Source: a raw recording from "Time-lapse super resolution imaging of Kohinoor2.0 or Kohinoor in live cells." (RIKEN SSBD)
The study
The dataset holds live-cell movies of COS7 cells (African green monkey kidney line) expressing the photoswitchable green fluorescent protein Kohinoor2.0 or its parent Kohinoor, targeted to actin or mitochondria and imaged on a SPoD-OnSPAN microscope at about 1 W/cm2.

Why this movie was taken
It is one of two reconstructed mitochondrial movies. The cell expresses tsCOX8-Kohinoor2.0, which targets the mitochondrial matrix, and is kept at 37 C in 5% CO2; no drug or stimulus is recorded. Greyscale is reconstructed fluorescence. Each frame is computed from 9 polarization-modulated exposures of 47 ms (488 nm excitation and on-switching, 405 nm off-switching), so fast motion within a frame may be blurred. Reconstruction suppresses background; brightness does not directly measure protein concentration, and fine grain may be noise. Single panel, 5.1 x 5.1 um region inside a cell, enlarged 2x to 0.01 um per pixel. 398 frames, one every 0.5 s, 0 to 198.5 s. Contrast is fixed (gamma 0.8), with no added bleach or drift correction.

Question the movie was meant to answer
Not stated in the record; probably, what can be followed of mitochondrial shape, position and connections over about 3 min at two frames per second?

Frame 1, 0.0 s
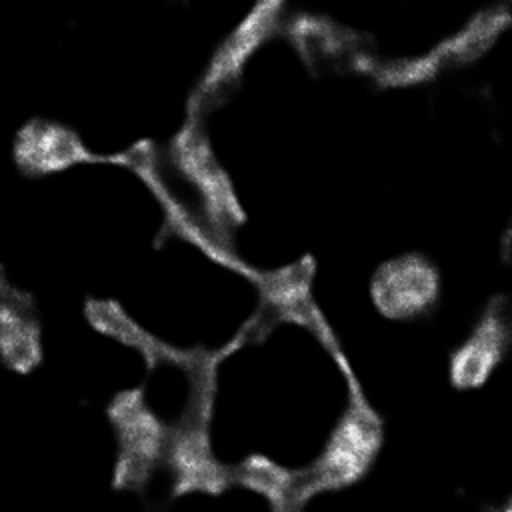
The mitochondria of this COS7 cell are filmed from the inside: the tsCOX8 presequence sends Kohinoor2.0 through the import machinery into the matrix, so the signal traces the compartment enclosed by the inner membrane, while the outer membrane and cytoplasm stay dark. In mammalian cells generally, this compartment is continually remodelled. Kinesin and dynein pull tubules along microtubules, mitofusins and OPA1 fuse outer and inner membranes, and Drp1, often at ER contacts, cuts them. The movie asks how much of this traffic can be followed in one small patch over about three minutes.

At the start the patch holds a partly branched network. Narrow matrix tubules, roughly 0.15 µm across, link swollen segments around a closed loop, and a fine neck ties a bulb about 0.65 µm wide to the same network. Such bulb-and-thread shapes could reflect membrane tension, pulling or early constriction; one frame cannot say which. A rounded mitochondrion lies apart, though it could be a tubule end seen end-on. Beside the long thin tubule, a thicker one ends in a blunt tip, with faint matrix signal between them that may be a link or just out-of-focus overlap. Darker patches inside the wider bodies could be cristae excluding the matrix marker, but grain at this scale is ambiguous.

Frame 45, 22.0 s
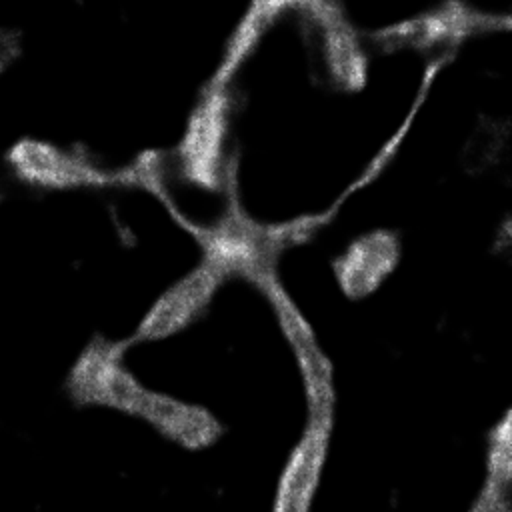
The network is rewired within 22 s, gaining one branch while breaking another. The central junction's short stub first swells, then from about 3.5 s sends out a thin matrix tubule that covers roughly 1.8 µm in 2 s, near 0.9 µm/s, before its tip leaves the patch. That speed fits motor-driven "dynamic tubulation", in which KIF5B draws thin tubules out along microtubules in COS-7 and other mammalian cells (PMC7478960), though entry from another focal plane could contribute. Its far end comes back into view beside the upper-right mitochondrion and from about 11 s stays attached as both move, suggesting fusion; matrix mixing is not shown.

That mitochondrion meanwhile parts from its neighbour between 11 and 18.5 s, leaving a blunt end, probably by Drp1-type fission. The closed loop also opens: its base slips out of the patch, and by 11 s the lower-left arm ends freely, then unfolds into a hook, so the closure was either cut or partly overlap. The thick blunt tubule swings clear of its thin neighbour, making overlap or a transient link likely. By 22 s the junction sends up another thin branch. The rounded mitochondrion is linked by dim matrix signal to a neighbour at about 3.5–7 s and brushes the new tubule near 7.5 and 18.5 s, but none of these contacts lasts.

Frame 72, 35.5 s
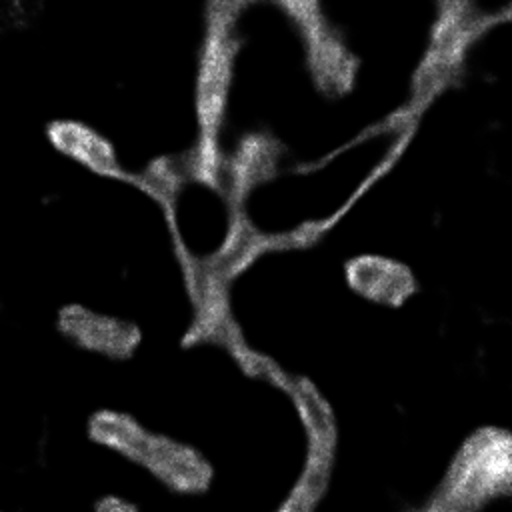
The network sheds two pieces from its lower-left arm by successive breaks, most simply read as Drp1-type fission. The outer hook separates between 25 and 26 s and becomes a free mitochondrion about 1.3 µm long. The next bulb stays tied to the junction while the segment behind it narrows to a thread, faintly visible at 33 s. By 35.5 s the bulb is a separate short rod, leaving a pointed stub. Pulling may have helped thin the neck.

Elsewhere the network gains membrane. The bridge to the upper-right mitochondrion thickens from a thread by 24 s, consistent with matrix entering it and strengthening the case for fusion, then thins again. The branch rising from the junction swells into a bulb. A thin matrix tubule then crosses the network: it leaves the left arm at 33 s, runs past the bulb-bearing branch by 34 s with its tip free, and reaches the bridge by 35 s as its rear end lets go of the left arm. Front and rear move the same way, so motor transport of a short thin tubule fits better than a branch growing out of the bridge. The rounded mitochondrion is held against the bridge by a dim neck from about 24 to 33 s, then moves away, so even a 9 s contact produced no lasting connection.

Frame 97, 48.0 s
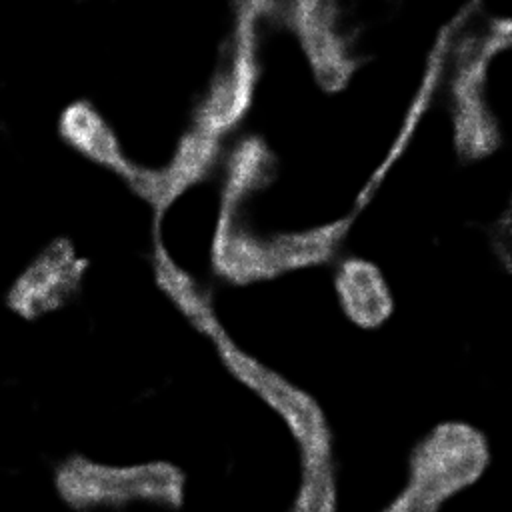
The network splits into two systems as its junctions come apart and one tubule changes partner. The vertical upper tubule clears the bulb-bearing branch: they look joined until about 39.5 s, but a dark gap lies between them by 42 s, so they either separated or had only overlapped. Over the same seconds its lower end becomes continuous with the left arm and stays so to 48 s, suggesting fusion there, though close overlap is possible. Between 46 and 48 s the bulb-bearing branch also leaves the lower junction. Drp1-type fission is the simplest reading, although an unresolved contact pulling apart would look similar. Its freed base is now broad and rounded, probably because tension relaxed and matrix flowed back in.

The remaining backbone depends on a thread beside the former loop, which thins but persists, showing that narrowing alone does not mean a cut. The thin tubule that crossed the network completes its passage, its rear end drawing up to the upper-right mitochondrion by 37.5 s. At 46–48 s that mitochondrion's blunt end swings away while the bridge runs separately toward the edge of the patch, so their attachment has moved or been lost. The rounded mitochondrion touches the bridge at 39–40.5 s, leaves, and is against it again by 48 s.

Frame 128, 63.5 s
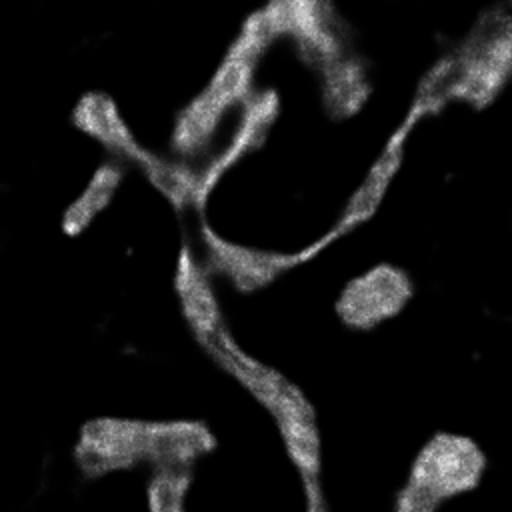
The mitochondria near the former loop exchange partners. The backbone's persistent thread thins to near invisibility by 53 s and is an open gap by 54.5 s, the tubule below tapering to a point, so this neck probably does break, by Drp1-type scission with or without pulling. Within about a second, at 55.5 s, that tubule, the base of the left arm and the branch-bearing bridge all meet at one spot. By 63.5 s the lower tubule has drawn away again with a pointed tip and only dim strands behind it, and the upper vertical tubule has left the left arm, whose base now abuts the branch. Such brief union could be transient "kiss-and-run" fusion, as recorded in HeLa and mouse fibroblast mitochondria (PMC3359327), or mere docking; without matrix exchange shown, neither is proven.

The bridge meets the upper-right mitochondrion again by 58.5 s, while a swelling persists between thin stretches, suggesting uneven matrix distribution along a membrane under tension. The left rod, after brushing the left arm's bulb near 55 s, gains a dim neck to that arm from 61.5 s. Between 61 and 63.5 s a tubule arrives from below against the lower-left rod, forming a T that may be only contact. The rounded mitochondrion hangs from the bridge by a dim neck at 48–52.5 s, then is free.

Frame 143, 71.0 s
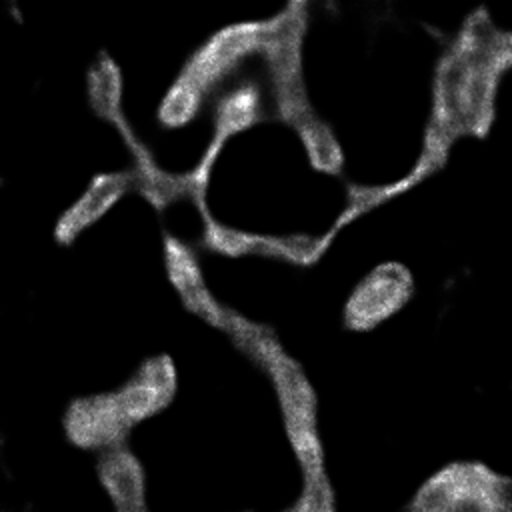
The network is drawn into new contacts without clearly fusing at any of them. The right arm of the upper arch extends toward the bridge and meets it by about 66.5 s. At 70–71 s the bridge is bent into a corner facing that tip, across a dim gap. Such bending suggests a mechanical link, perhaps mitofusin tethering or a matrix thread too fine to resolve, though motor pulling on the bridge alone is possible.

The left rod holds on to the left arm throughout, and their link brightens from a dim neck toward tubule level at times, so this join is either fusion or very firm docking. The bridge's earlier swelling spreads out by 67–68.5 s and bulges re-form elsewhere, so matrix probably shifts along a tubule under changing tension. The neighbouring branch thins at its neck while its tip rounds into a bulb.

The T beside the lower-left rod proves to be reversible contact: the pieces part by 66 s and meet again by 70–71 s. The lower tubule keeps dim strands to the junction until about 67.5 s, then only a barely visible one at 71 s, so complete scission is uncertain. The isolated mitochondrion elongates and shows dark internal patches, possibly cristae.

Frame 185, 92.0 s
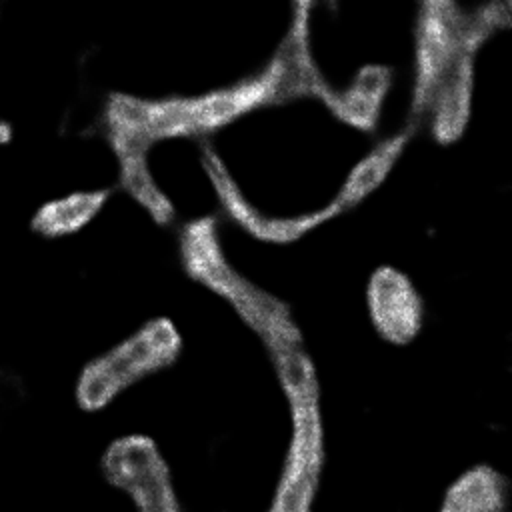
The network's old central junction comes apart, and its pieces find new partners. By 74.5 s the left arm has parted from the bulb-bearing branch, which now runs smoothly into the bridge as one curved tubule; fission or the pulling apart of a docked contact would fit. The arch's right arm meets the bridge at 74.5 s, then separates by 78 s, and the bridge's corner straightens. That release supports the earlier idea of a mechanical link. By 88.5 s the freed arm has swung upward on a thin neck.

The left arm brushes the arch's blunt end repeatedly from about 82 s and by 92 s joins it with matrix signal continuous across the corner, suggesting fusion, though overlap remains possible. Meanwhile the bridge's terminal bulb slims into a pointed tip against the arch, probably as matrix redistributes, while its other end narrows beside the upper-right mitochondrion.

The left rod keeps its hold on the left arm, broadly at 79–85 s, then draws out to a point with only a trace of signal between them at 91.5–92 s. The lower tubule regains a thread to that arm at 77.5–83 s, loses it by 86.5 s and meets its tip again near 90.5 s, again suggesting transient tethering. The T pieces meet once more at 82–83.5 s and part by 85 s.

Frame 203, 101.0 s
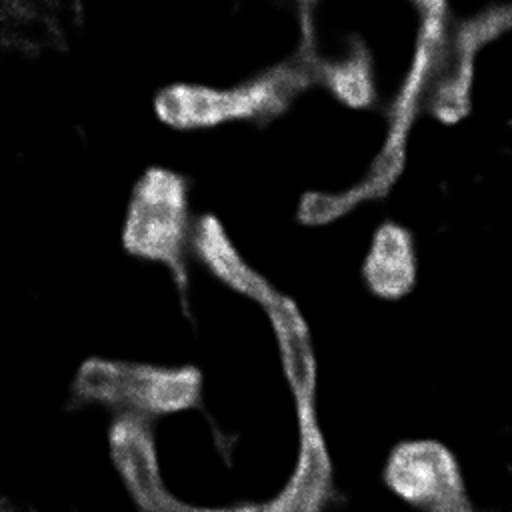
The network trades one connection for another: the left arm leaves the arch as it joins the left rod. The corner that looked fused at 92 s narrows to a thread by 93.5–98 s and is an open gap by 101 s, so that union was brief, or was only contact, before scission or pulling apart. Meanwhile the neck that had almost parted rod and arm refills: signal between them is broad by 93–95 s, and by 98–101 s the two have rounded into one compact body about 0.6 by 0.9 µm. This is stronger evidence of fusion than touching alone, with membrane tension probably relaxing.

That body keeps a thin tail, and the lower-left rod puts out another thread by 98 s as it pivots; both could be motor-drawn. The rod again abuts the T tubule, which now curves below into the long lower tubule, so these are probably one U-shaped mitochondrion. The long tubule's upper tip lies against the arm at about 94–97.5 s. The bridge's free end withdraws about 1 µm, while its other end regains broad continuity with the upper-right mitochondrion. The arch's right arm lies broadly against it from about 94.5 to 99 s, then shrinks back to a dim trace by 101 s.

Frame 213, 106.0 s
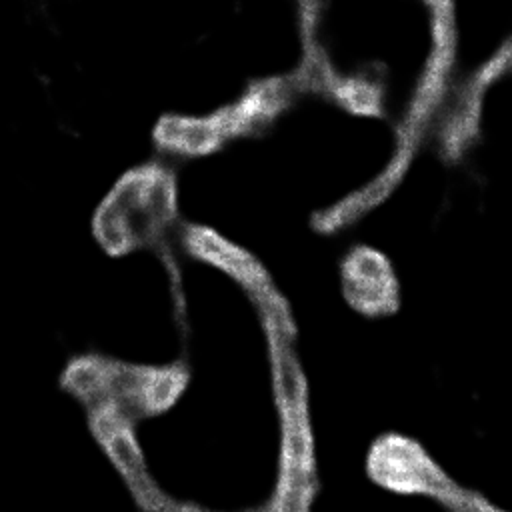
The network keeps probing for contacts with fine matrix threads, most of them short-lived. The bridge's free end shoots out a thread about 0.6 µm long toward the arch within 1 s. The thread shortens by 103.5 s and is gone by 104.5 s, leaving a blunt tip; brief motor pulling followed by elastic recoil would fit. The lower-left rod likewise loses its hanging thread by about 105 s.

The compact body's tail does the opposite: it lengthens and from 104.5 s meets the rod's near end, though the signal is too faint to call this fusion. Meanwhile the body's matrix shifts to a bright rim around a dark centre, perhaps through cristae rearrangement, flattening or curling. By 106 s dim signal also links it to the arch and the long tubule, probably as tethers.

The rod's junction with the U-shaped mitochondrion becomes broadly continuous by 106 s, which favours fusion after repeated docking, though overlap remains possible. The U's long arm loses its narrow waist, consistent with matrix evening out; that constriction did not lead to a cut.

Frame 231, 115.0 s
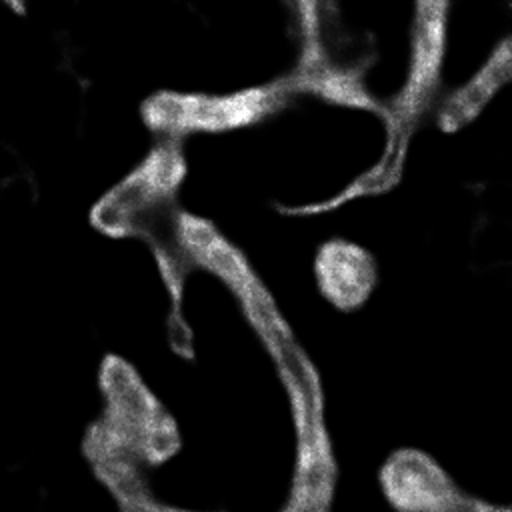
The isolated mitochondrion is docked on the network once more: the bridge's free end stays attached by a dim neck from about 107 to 114 s, with one brief fade. The bridge tip bends toward it and the partner draws out at 109–110.5 s, so the link probably bears tension. By 115 s they are apart, the partner has rounded up, and the bridge has sent a thread about 0.75 µm in another direction within 1.5 s, a motor-like speed. Tethering or brief fusion is possible. The partner's transient rim-and-core pattern could reflect cristae rearrangement.

The arch's right arm meets the bridge at about 110.5–111 s and draws into a smooth, continuous strand by 115 s, favouring fusion over its earlier contacts, though it may simply run alongside.

The compact body's tail leaves the rod by about 109 s and later swells at its tip, so that meeting was temporary. The body's links to the arch and long tubule persist and broaden, making true continuity more likely. The rod folds into the U's short arm as one broad mass, which could be fusion or close packing.

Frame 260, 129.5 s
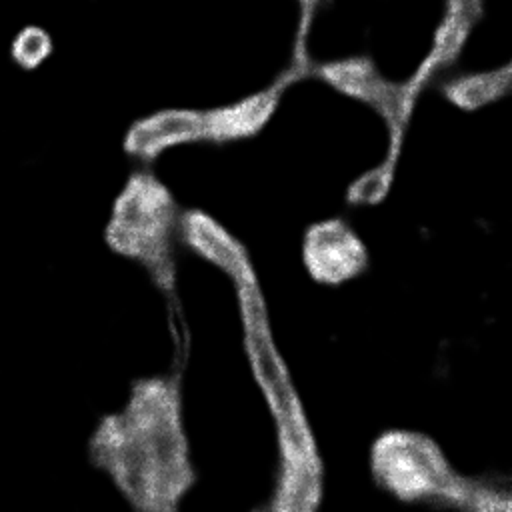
The network reconnects the compact body to the U-shaped mitochondrion through a new fine tether. The body's bulb-tipped tail draws into a thin thread by 124.5 s, reaches the U's short arm by 127 s and stays attached at 129.5 s, probably by motor pulling and then docking or fusion. Its double outline could be a flattened tubule or sideways motion during the exposures.

The bridge's thread reaches about 0.6 µm farther by 117.5 s, then withdraws by 119 s, suggesting lost motor grip. Its tip holds the isolated mitochondrion by a dim neck from 118.5 s until about 125.5 s; the neck lapses as the tip swells and is faintly back by 128 s, so this contact breaks and re-forms within seconds.

The arch–bridge join persists while its arms thin and bulge, strengthening the case for fusion and suggesting matrix redistribution. The long tubule buckles at 120–122 s, then straightens, implying brief compression or sideways pulling. Its link to the compact body darkens at 122 s and stays narrow, so my earlier inference of true continuity there was too strong. The body's dark centre fills in by 127–129.5 s, so that pattern was reversible.

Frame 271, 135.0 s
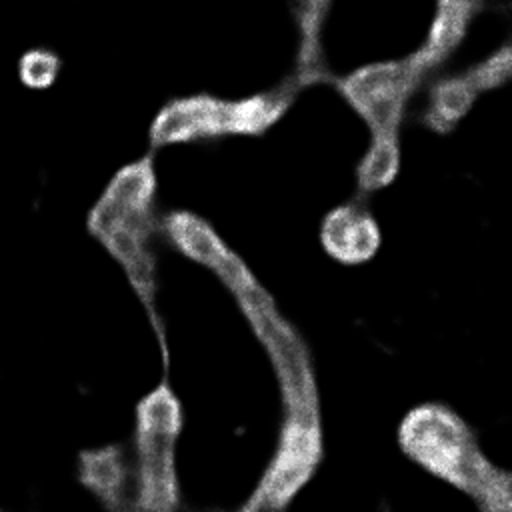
The network's lower-left mass unfolds into two arms, the rod and the U's short arm. A dark gap opens between them by 130.5 s and is clear by 133 s, so part of the broad mass was close packing or overlap. Yet matrix signal still joins the two arms at their base below the gap at 132.5–134.5 s, so a real connection there remains possible.

The new tether now bears load. Its double outline resolves into a single thread by 130.5 s, and by 135 s the compact body tapers toward it while the short arm's tip is drawn to a point. The body's link to the arch is also pulled into a sharp neck. The long tubule bows outward from 132 s, probably by sideways pulling or compression.

The bridge tip keeps a neck to the isolated mitochondrion through the interval. By 135 s both have shifted toward the arch, the partner by about 0.25 µm, supporting mechanical coupling. The arch–bridge junction broadens into a continuous matrix triangle, favouring true fusion there. The partner's rim-and-core pattern returns, perhaps from cristae rearranging or rotating.

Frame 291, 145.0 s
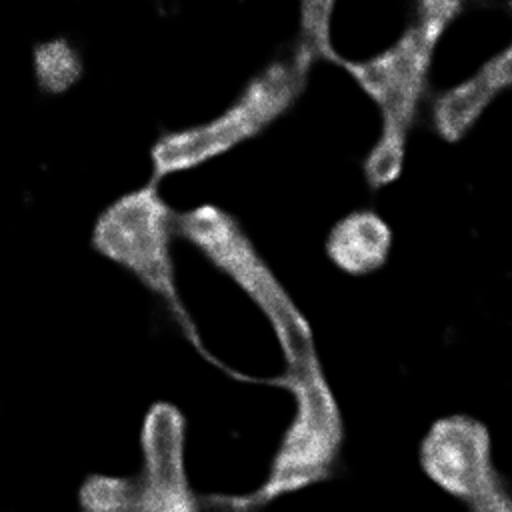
The compact body's tether changes partners, from the U's short arm to its long arm. At 136.5 s a spur projects past the short arm's tip, and by 138.5 s the thread reaches the long tubule. That advance of about 0.9 µm in 2 s fits motor-driven extension along a microtubule. The released short arm then rounds up, supporting earlier tension but making its join with the tether transient docking rather than lasting fusion. By 145 s the thread curves and the long tubule draws out into a small cone where it meets it, suggesting membrane continuity, though matrix exchange is unproven.

The rod and short arm keep their shared base throughout, and the thin bend of the U runs from it to the long tubule along the edge of the patch. This strengthens the case for true continuity between rod and short arm, although one marker cannot exclude overlap.

Meanwhile the arch's left arm lengthens and slims, then widens toward the arch by 145 s, consistent with matrix redistribution. The bridge's neck to the isolated mitochondrion, unbroken since 135 s, is lost by 144 s, so some 15 s of attachment was still reversible.

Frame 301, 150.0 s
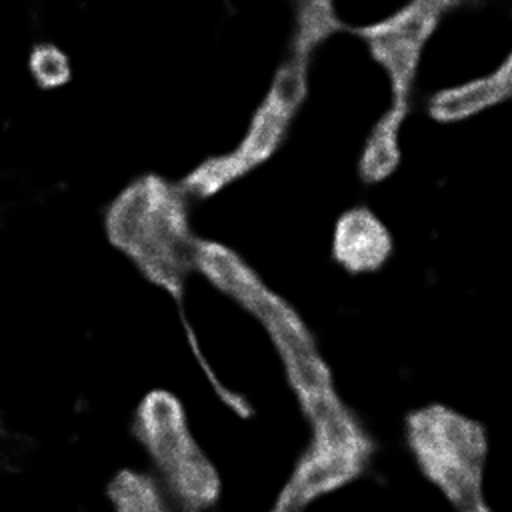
The compact body loses its hold on the long tubule. The curved tether stays attached through 148.5 s, its far end thickening, then lets go between 149 and 150 s. It straightens and its blunt tip ends about 0.6 µm from the tubule, whose drawn-out cone smooths over. Recoil, with the tubule shifting away, fits release of a tension-bearing contact, so docking now looks likelier than the membrane continuity I favoured, although rapid fission of a true junction would look the same. The body's dim neck to the tubule's upper end survives.

The rod and short arm part along a dark gap from about 148.5 s, and the strand to the long tubule leaves view, so their shared base was reversible or now lies below the patch.

The arch's left arm bends while its lower end swings toward the body's flank, preserving a dim link. Its double outline persists through 149 s, which motion blur alone would not explain; internal cristae or reconstruction edges could. The arch–bridge junction thins to a very fine waist but holds.

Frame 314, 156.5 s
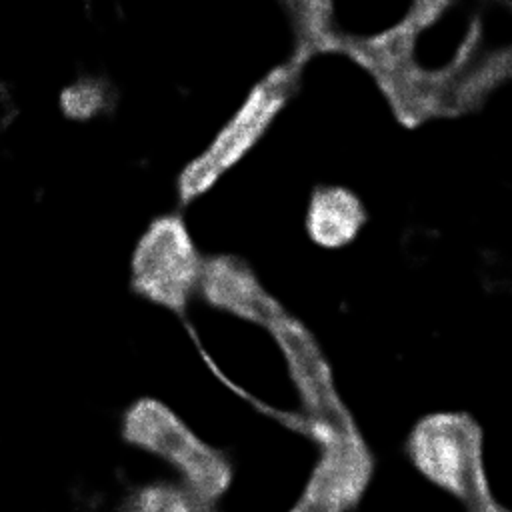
The compact body re-forms its fine attachment to the long tubule within a few seconds of losing it. The free tether is still short of the tubule at 151 s, then curves and grows by roughly 0.5 µm to meet its flank by 154.5 s, probably drawn by motors. A bright spot marks the join at 156.5 s. Repeated landing at nearly the same site suggests a persistent tethering spot or shared microtubule track, though fusion remains unproven. At its other end, the tubule is drawn toward the body's base and looks continuous with it at 152–153 s, then rounds up, leaving only a dim link, so that stronger connection was brief or overlapping.

The bridge loses its neck to the isolated mitochondrion by 152 s. Its end then withdraws and broadens into the blunt tubule beside it by 154.5–156.5 s, suggesting fusion, and a thin matrix strand appears nearby. The arch–bridge waist thickens again, favouring true continuity there. The arch's left arm straightens while its link to the body sharpens into a neck, consistent with tension.

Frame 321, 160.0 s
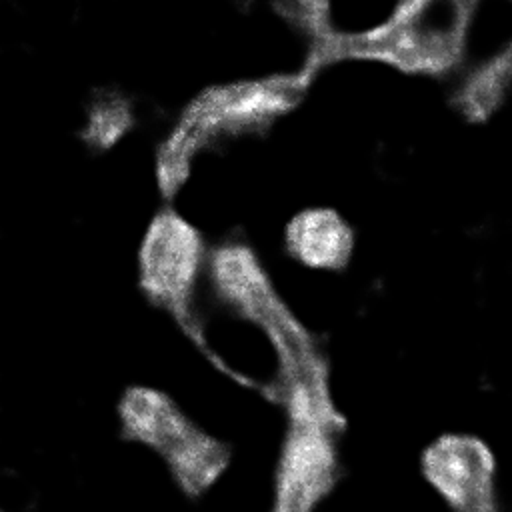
The arch's left arm is pulled sideways into an elbow while both ends stay attached. It is straight until about 157.5 s, begins to bow at 158 s and is sharply bent by 159 s. Its ends stay about as far apart as before, so motor pulling on its flank fits better than end-to-end compression. It thins at the elbow, then looks wide and ragged at 160 s, probably from motion during the exposures. The neck to the compact body survives this strain.

The bridge and the blunt tubule beside it part between 158 and 160 s, so the fusion I suggested there was more likely docking or overlap, unless a rapid cut followed. The thin strand still appears to close a loop with the bridge.

The U has also lost an arm: by 160 s its former short arm lies free as a rod with both ends in view, cut or detached near the edge of the patch. The body's tether follows the long tubule as it shifts about 0.3 µm toward the body, which favours firm attachment. The body's base draws into a cone around the tether, while a small spur appears on the tubule's opposite flank.

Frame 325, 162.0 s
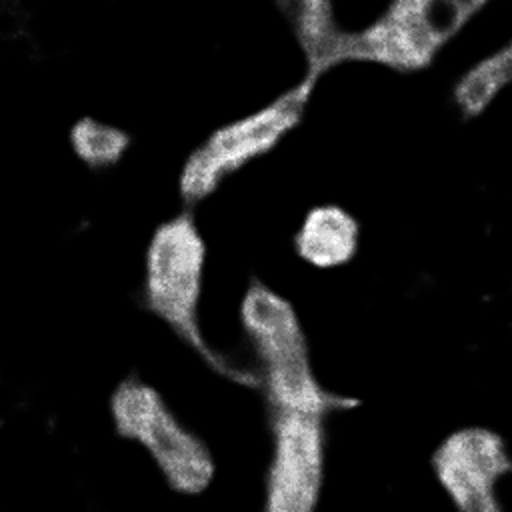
The arch's left arm springs out of its elbow, which fits release of the sideways pull inferred earlier. The bend has largely relaxed by 160.5 s, and the arm then settles into a gentle diagonal as its lower end moves inward. Its ragged outline vanishes with the bend, supporting motion blur. The necks at both ends survive, so neither the strain nor its release cut the tubule.

The long tubule's upper end withdraws about 0.4 µm from the compact body, and the dim signal between them is gone by 160.5 s; that side-to-side link was probably only contact or overlap. Meanwhile the spur on its far flank lengthens to about 0.4 µm, in line with the body's tether. At 161 s the two look like one thread crossing the tubule, so the tether may pass over or under it, drawn on by motors along a microtubule, rather than being attached to it. A separate branch pulled from the tubule along the same track remains possible.

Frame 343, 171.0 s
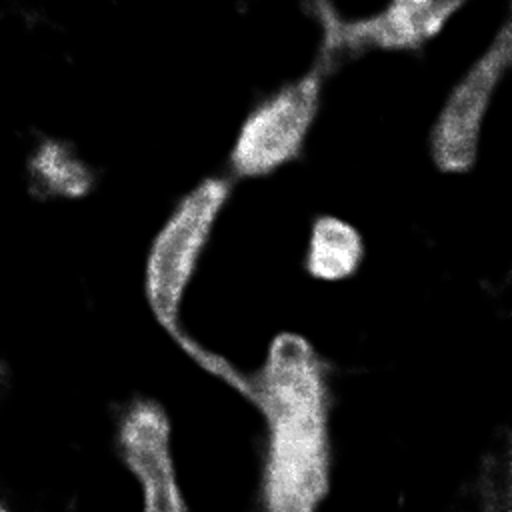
The compact body is stretched between its two attachments while the arch's left arm shortens. From about 166.5 s the body slims and lengthens from roughly 1.1 to 1.5 µm, as the arm rounds into a spindle and the neck between them shifts about 0.5 µm toward the arch. A pull passed through that neck fits; the opposite shape changes need no matrix exchange. The neck is dim but present at 171 s, so long-lasting constriction still has not led to visible scission.

The spur across the long tubule blunts and shortens by 165–166.5 s and is essentially gone by 168 s, probably through lost motor grip. The tether nevertheless stays attached, thickens and gains a broader base on the tubule's near flank. This favours real attachment, perhaps fusion, over the simple crossing I suggested, though a crossing thread that withdrew its tip could look similar.

The blunt tubule that had left the bridge advances again, its tip moving about 0.7 µm between 168 and 170 s; a dim strand ties it to the bridge at 167.5–168.5 s and then disappears.

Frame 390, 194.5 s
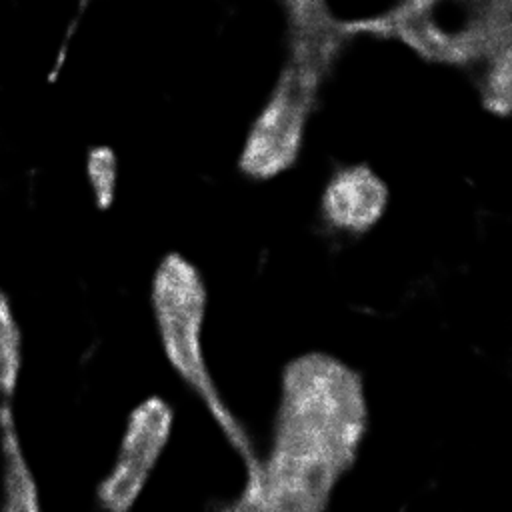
The compact body finally separates from the arch. Its dim neck to the arch's left arm survives to 181 s but is an open gap by 182 s, with both new ends blunt. This long-lived constriction does end in a break, consistent with Drp1-type scission, though tension alone could have parted a weak tether. The arm then reopens broadly into the arch, probably as tension relaxes and matrix redistributes.

The body's other link had weakened first: the thickened tether ends bluntly beside the long tubule by 179 s, across a dim gap, so the fusion I favoured there now looks more like docking. After 188.5 s that end thins again and extends along the tubule's flank, meeting its base by about 191 s. The body straightens into a tadpole shape, its head withdrawing about 0.7 µm, as motor pulling on the tail would produce.

The long tubule widens from about 0.65 to 0.8 µm, perhaps by shortening or flattening. The isolated mitochondrion drifts close to the arch's left arm near 187–190 s and leaves without a measurable link. The blunt tubule withdraws toward the bridge and appears joined by 194.5 s, though overlap remains possible. A fine matrix thread enters the patch near the small left-hand mitochondrion between 190.5 and 194.5 s.

